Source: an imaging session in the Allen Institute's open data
# In a resting mouse, slow gratings make the inhibitory cells of visual cortex beat at 4.5 Hz

A pattern of stripes drifts across a screen at one cycle per second. If the mouse watching it is running, the inhibitory neurons of its primary visual cortex answer with a smooth swell of activity. If the mouse has been sitting still, they often answer with a beat. Hundreds of cells, from just under the brain's surface to 300 µm down, rise and fall together four or five times a second. Nothing on the screen has that rhythm.

The mouse in this session alternated between long spells of running and long spells of rest, so the same 500 interneurons met many of the same stimuli in both conditions. Rest changed which cells were active, how closely they moved together and what they did with a visual input.

## The circuit and the experiment

Cortical interneurons release GABA and come in several families. Parvalbumin cells inhibit the cell bodies of excitatory neurons, and somatostatin cells inhibit their dendrites. VIP cells mostly inhibit other interneurons. Neurogliaform cells, common near the surface, spread a slow and diffuse inhibition. In this four-month-old female, the calcium indicator jGCaMP8s was targeted to inhibitory cells in general. The families were therefore recorded together but cannot be told apart, and every cell-type assignment below is a guess.

Eight planes, each 400 µm wide, were imaged 10.7 times a second for 63 minutes. They were scanned in four staggered pairs, so the population as a whole was sampled 43 times a second. They lay between 40 and 305 µm deep, from layer 1 to roughly the top of layer 4. Cells seen in two planes were counted once. Response sizes are given as percentages of a cell's average fluorescence, which follows its firing indirectly.

There was no task. The head-fixed mouse stood on a freely turning disc and saw 1,092 gratings, each lasting two seconds and moving in one of eight directions, with one-second gaps. On 28 further trials the grating was omitted. A contrast series ran from 5% to 80% at one cycle per second. A speed series ran from 1 to 15 cycles per second at 80% contrast. Each series was shown twice, with six minutes of grey screen in the middle. The logged stimulus times were 20 seconds early and were corrected from the cells' own responses, which agreed on the shift in all four blocks.

The mouse ran for 23% of the session, but seldom during the contrast series. It spent 49% at rest, meaning still and more than 30 seconds past its last run. No pupil or eye recording was available, so arousal can only be inferred.

## Running and rest recruit different interneurons

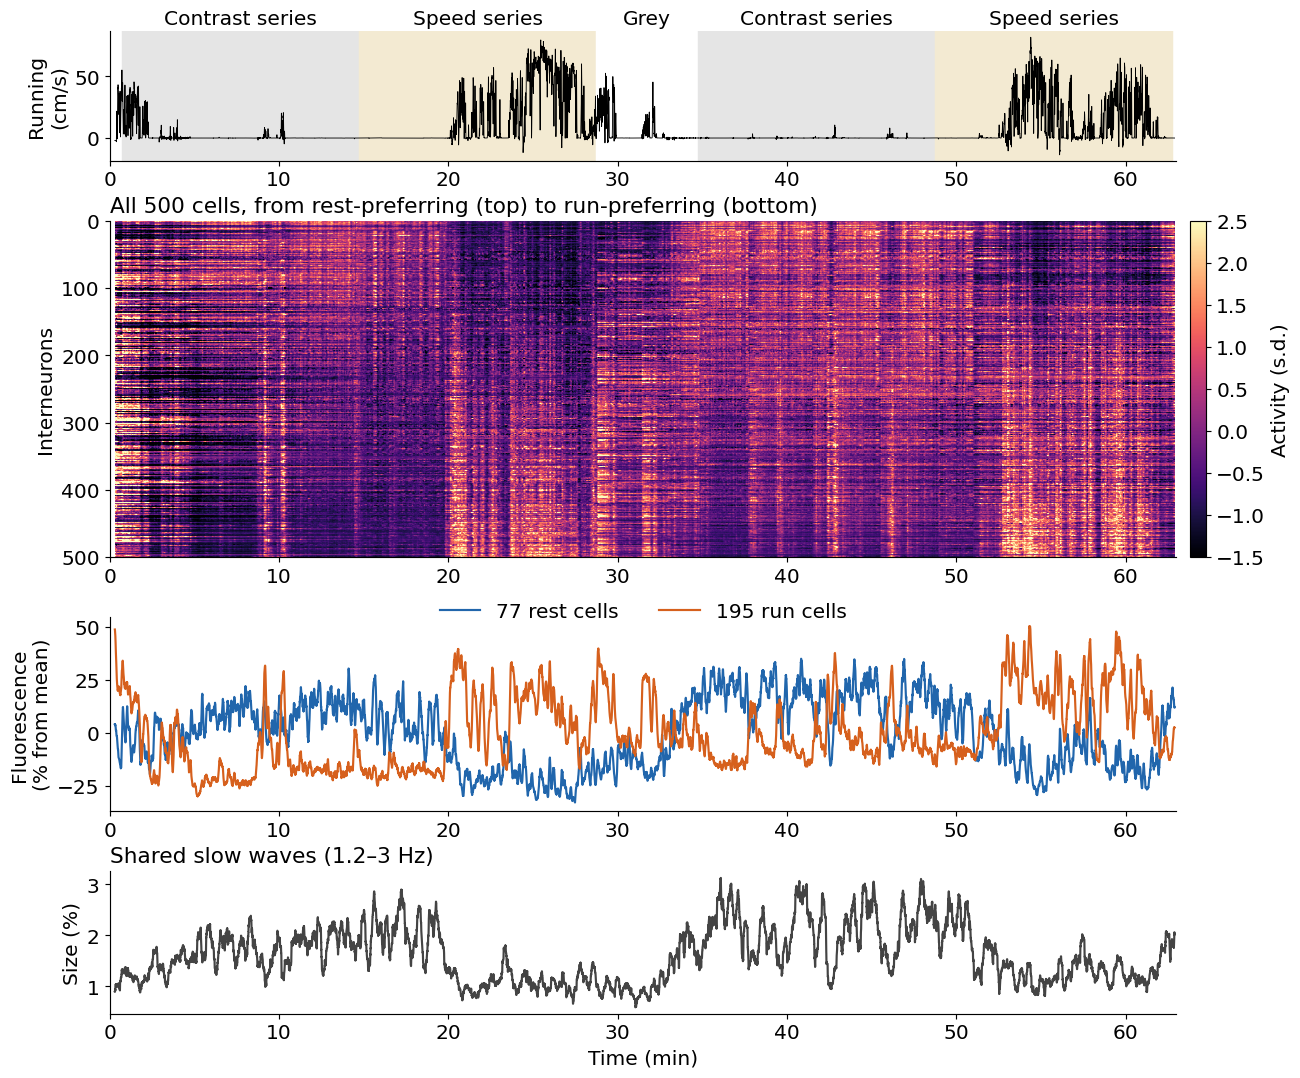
During the speed series, which contained both behaviours, 195 cells (39%) were at least 10% brighter during running in both halves of the session. Another 77 (15%) were at least 10% brighter during rest. Call them run cells and rest cells, although they are the two ends of a continuum. On average, run cells gained 33% in their preferred state and rest cells 27%.

The preference was a stable property of each cell. Measured half an hour apart, it correlated at 0.86 across cells, and only four cells clearly changed sides. It also depended on depth. Rest cells made up 24% of interneurons in the top 120 µm but 9% at 255 µm and below. Run cells were scarce in the shallowest plane (11%) and most common at 255 µm (54%). That shallowest plane, in layer 1, was the only one where rest cells outnumbered them.

The focus drifted by 5 to 12 µm during the hour, but drift cannot account for the rest cells: 97% kept their preference when rest followed running instead of preceding it. Nor were they a product of the surrounding mesh of axons and dendrites, the neuropil. It dimmed slightly as they brightened, and 89% of them preferred rest even before its signal was subtracted.

Bugeon and colleagues (2022, Nature) identified interneurons by gene expression after imaging them. Most VIP cells preferred running, whereas parvalbumin basket cells and one neurogliaform subtype were among those that preferred synchronized stillness. Across subtypes, the preference tracked the expression of acetylcholine receptors. One modulator released during arousal could thus excite some interneurons and inhibit others. The superficial rest cells here may include those neurogliaform cells.

## Rest is more than not running

During long rests the interneurons joined in irregular slow waves, whose size is shown in the bottom trace above. At 1.2 to 3 Hz, the average correlation between two cells rose from 0.026 during running to 0.088, and the size of the shared fluctuation nearly doubled. Rest cells were the most tightly coupled, correlating with each other at 0.17, against 0.05 among run cells. The waves needed no stimulus, since they also appeared on the grey screen.

Stopping did not produce this state at once. Across eleven long stops, run cells had completed about three-quarters of their eventual fall after 20 seconds, while rest cells had made only about a third of their rise. For a while neither group was very active. Even a long stop was not always enough. Through a motionless minute and a half early in the grey period, pairs of cells remained as independent as during running (0.019). Some three minutes later, before the same empty screen, they were synchronized (0.073).

Small movements nudged the circuit back. After 86 twitches of the disc that did not lead to running, run cells rose by about 4% and rest cells fell by 6% within two seconds. Neither group gave a detectable warning in the half second before these twitches or before 17 running starts. At the end of three long rests, run cells did step up tens of seconds ahead of running, but the mouse was already fidgeting.

The likely cause is a slow withdrawal of arousal signals, which lets the cortex fall into alternating active and quiet phases. Head-fixed mice often fall asleep during imaging (Turner and colleagues, 2020, eLife). This one may have dozed, but the recording cannot distinguish sleep from drowsiness.

## Slow gratings set off a faster rhythm

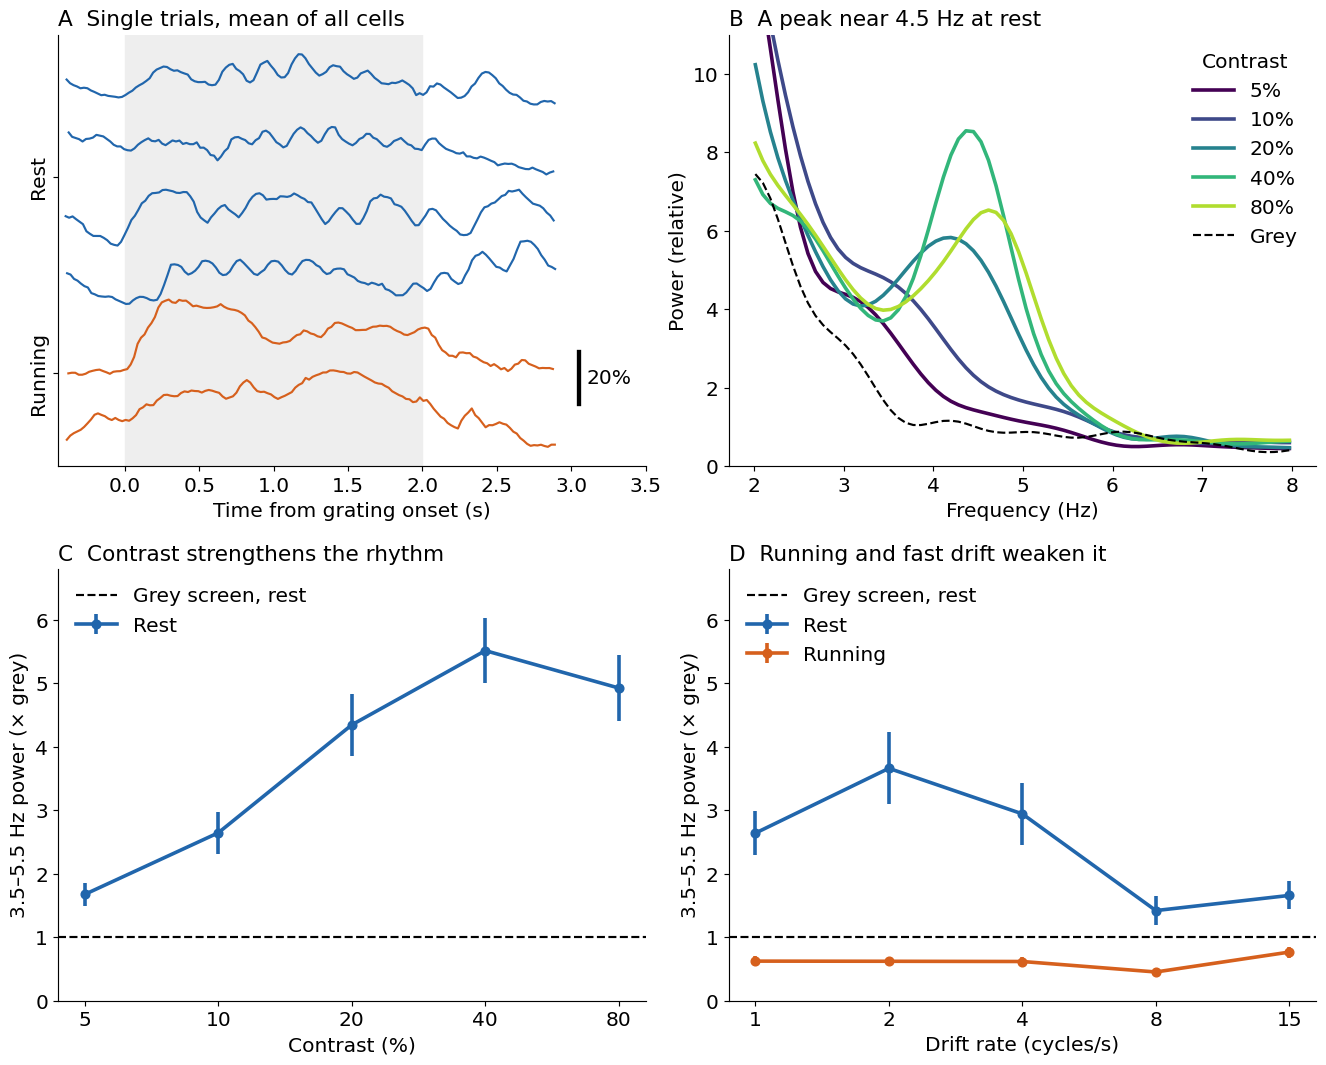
At rest, a grating added a regular beat to those irregular waves. Panel A shows some of the clearest examples. Power between 3.5 and 5.5 Hz was 1.7 times its grey-screen level at 5% contrast, 4.3 times at 20% and about five times at 40% and 80%. A distinct peak appeared from 20% contrast, and shifted a little, from 4.2 Hz there to 4.6 Hz at 80%. When a grating was omitted, power matched that of the synchronized part of the grey period. Against this stricter reference, the strongest gratings raised it about fourfold and the faintest hardly at all.

For gratings of at least 20% contrast and at most four cycles per second, roughly half of 292 resting trials crossed a threshold that only one stimulus-free period in twenty reached, or a third with the stricter reference. None of 134 running trials did. Fast motion also weakened the beat: at 8 and 15 cycles per second, resting power was only about 1.5 times the grey level.

The brain set the tempo. The rhythm stayed between about 4 and 5 Hz whether the stripes drifted at one, two or four cycles per second. Its phase differed from trial to trial, so averaging erased it.

It was also remarkably widespread. Some 81% of interneurons fluctuated in step with cells in other planes, including 90% of rest cells and 72% of run cells, and none fluctuated in opposition. During running only 5% were coupled at these frequencies. The neuropil carried the rhythm too, but 46% of cells remained coupled after its signal was subtracted in full, among them three-quarters of the rest cells and about a third of the run cells. Brain movement is an unlikely source, because the beat depended on contrast, was unrelated to disc movement and vanished when the animal moved most.

The beat seems to require stillness rather than deep rest. It appeared on 7 of 17 trials that fell in brief pauses between runs, and its strength barely depended on the preceding slow waves. Context may matter as well. In the first half of the session, an identical grating produced about twice the power in the contrast series as in the speed series. In the second half the difference was small, so it could reflect shifting arousal as easily as adaptation to continuous high contrast.

Rhythms of 3 to 5 Hz are known in mouse visual cortex. Nestvogel and McCormick (2022, Neuron) tied them to the loop between thalamus and cortex, and Einstein and colleagues (2017, Journal of Neuroscience) reported that they reduce neurons' responsiveness. Other work links 5 Hz activity to familiar stimuli and favours a cortical origin. This session cannot locate the source. It does show that interneurons with opposite preferences for running join the same phase of the beat. That suggests a common excitatory drive that comes and goes, rather than inhibitory families taking turns.

## Contrast changes the timing of inhibition more than its average

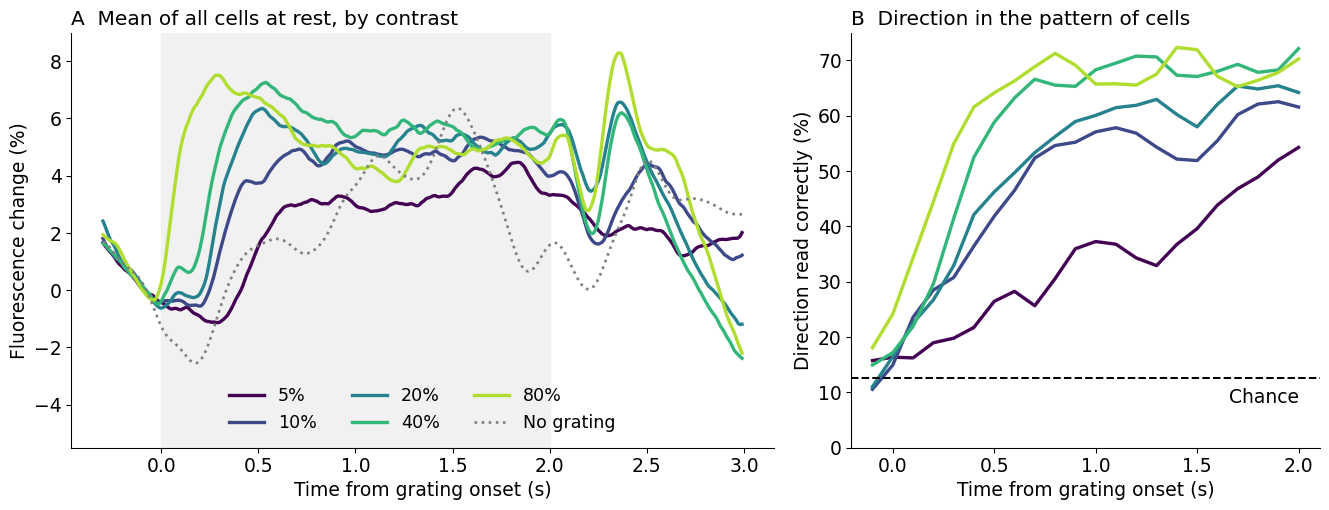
At rest, a sixteenfold increase in contrast had surprisingly little effect on the sustained activity of the average interneuron. It settled 3.4% above its starting level at 5% contrast and only slightly higher, between 4.8% and 5.7%, at all higher contrasts. The timing changed greatly. The population reached half its peak after 0.51, 0.36, 0.31, 0.26 and 0.08 seconds as contrast doubled from 5% to 80%. The trend repeated in both halves of the session, although the absolute times are uncertain by some tens of milliseconds.

Much of the plateau may not be a response at all. Activity sagged during each gap, and on the 11 resting trials with no grating it recovered by about 3% unaided. That estimate is noisy, but it means the late rise at 5% contrast cannot be separated from spontaneous recovery.

Individual cells were far from indifferent to contrast. As it rose, 27% of them settled at higher levels and 11% at lower ones. From the faintest grating to the strongest, the first group gained about 8% and the second lost about 6%. Cells that declined with contrast were most common in layer 1, where they made up 30%.

The end of a grating left a sharp mark. Activity dipped at 0.2 seconds after a strong, slow grating disappeared and rebounded at 0.36 seconds. This notch was detectable in 58% of cells at rest. It also appeared, more weakly, in the population during running, so it does not depend on the sustained beat.

The nearly flat average is thus partly a cancellation, perhaps because interneurons recruited by high contrast inhibit others. As for the timing, a strong input may drive the cells directly, while a weak one must build up through recurrent connections. Delays in the retina and thalamus, which grow at low contrast, probably contribute. The notch could reflect inhibition briefly outlasting the excitation that recruited it.

## The resting circuit still registers direction

The flat average also concealed an informative pattern. From the resting population's response to a whole grating, the direction of motion could be identified on 44% of held-out trials at 5% contrast and on 79% at 80% contrast, where chance is 12.5%. At high contrast most of this information arrived within half a second. At the lowest it was still growing when the grating ended (panel B above). The cells as a whole also had a bias: one axis of motion, probably the horizontal, raised activity by 7%, against 2% for the obliques.

Rest did carry a cost. With stimuli and trial numbers matched in the speed series, direction was read correctly on 79% of running trials and 54% of resting trials. The response to the slowest grating was also less than half as large at rest, about 6% against 13%. Some of this loss could begin at the eye, if a drowsy mouse's pupils narrowed or its lids drooped.

The 4.5 Hz beat was not the obvious culprit. Resting trials with a strong beat yielded the right direction 73% of the time, and those with a weak beat 76%, no reliable difference. This goes against the simple idea that the rhythm shuts vision out, at least for interneurons over two seconds. These cells probably inherit their direction preferences from the excitatory neurons that feed them, and that input may keep arriving on each cycle of the beat.

## Fast motion suppresses interneurons in lower layer 2/3

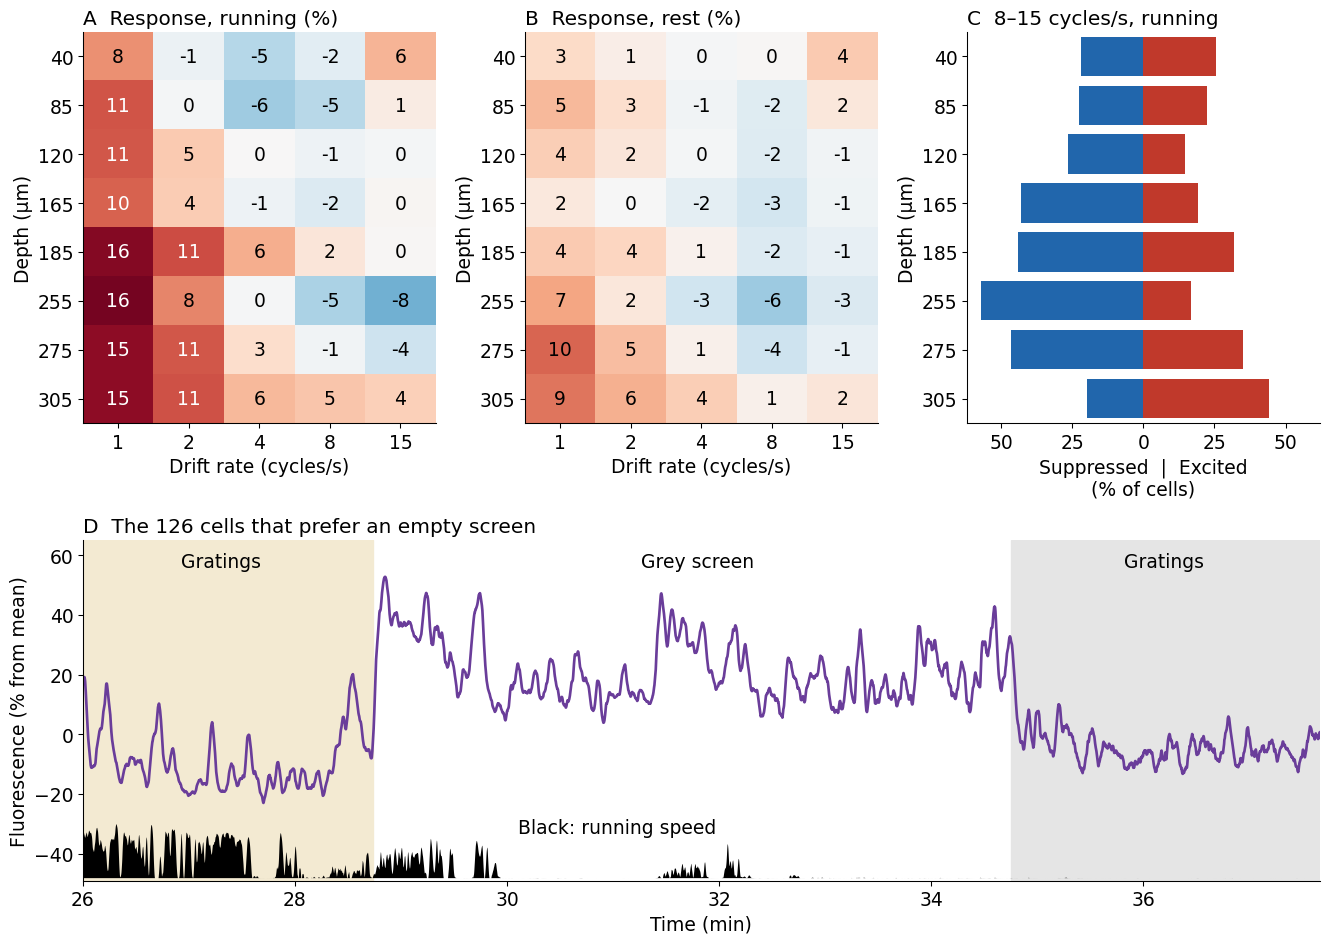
Slow drift excited interneurons at every depth. During running, one cycle per second excited 61% of cells and suppressed 6%, relative to the preceding gap. At eight cycles per second the balance was reversed, with 18% excited and 34% suppressed.

The suppression depended strongly on depth. At 255 µm, the two fastest gratings suppressed 41 of 72 cells and excited 12. Only 50 µm deeper, they suppressed 12 of 61 and excited 27. The plane between these was intermediate. Layer 1 had a profile of its own: on average its cells rose with the slowest and the fastest gratings, and fell at four cycles per second.

The deepest plane and layer 1 were spared by fast motion rather than driven by it, however. Their average activity rose no more than on the 15 trials of the speed series that had no grating. By the same comparison, fast gratings held the cells at 255 µm down by about 15%.

Individual cells' responses to fast motion repeated across the two halves of the session (correlation 0.91) and largely persisted at rest (0.73). The difference between depths was also present before any correction for neuropil. Each depth is represented by a single plane, however, and the layer boundaries were not confirmed anatomically.

One possible mechanism is that cells near layer 4 receive direct thalamic input, which follows rapid change well. Cells just above depend more on local excitatory neurons that prefer slow motion. A fast grating could then sustain the deeper cells while withdrawing the drive to those above. The planes may also hold different mixtures of interneuron families.

## A quarter of the cells prefer an empty screen

When the gratings gave way to six minutes of grey, average inhibitory activity went up. In all, 126 cells (25%) were at least 10% brighter on grey at both ends of the period, once while the mouse ran and once while it was still. Only 15 cells (3%) showed the opposite preference at both ends.

The grey-preferring cells rose within seconds, by a median of 31%, and stayed elevated until the gratings returned (panel D above). The mouse ran more slowly during the grey period, but at matched speeds the rise was still 27%. The same cells rose by 13% when a single grating was omitted elsewhere in the session, while the others did not rise on average. Such cells were common in all planes down to 275 µm and rare at 305 µm (7%). Across the population, the cells most suppressed by fast gratings tended to gain most on grey, even when the two measurements were taken more than 20 minutes apart (correlation −0.54).

A stream of gratings therefore holds many interneurons below their spontaneous level, and a one-second gap is too short to show by how much. Millman and colleagues (2020, eLife) found that VIP cells are suppressed by high contrast, in a pattern complementary to somatostatin cells. Inhibition from somatostatin cells is a likely mechanism here, although the affected group may include more than VIP cells.

Activity on the empty screen also retained the structure seen during vision. With the population-wide fluctuation set aside, pairs that varied together on grey had a modest tendency to prefer the same gratings (correlation about 0.2). They were much more likely to share their trial-to-trial variability during gratings (0.56). The same inputs and connections probably organize these cells with or without a stimulus.

## What this adds up to

In this one mouse, there was no single level of inhibition that vision turned up and running adjusted. Behavioural state shifted which interneurons were active, with a large group favouring running and a smaller, mostly superficial group favouring rest. Visual input redistributed activity among them, lowering it in many. In the still animal it also set them beating together. Whether that beat silences neighbouring excitatory neurons or simply follows them is a question that a recording of inhibitory cells alone leaves open.

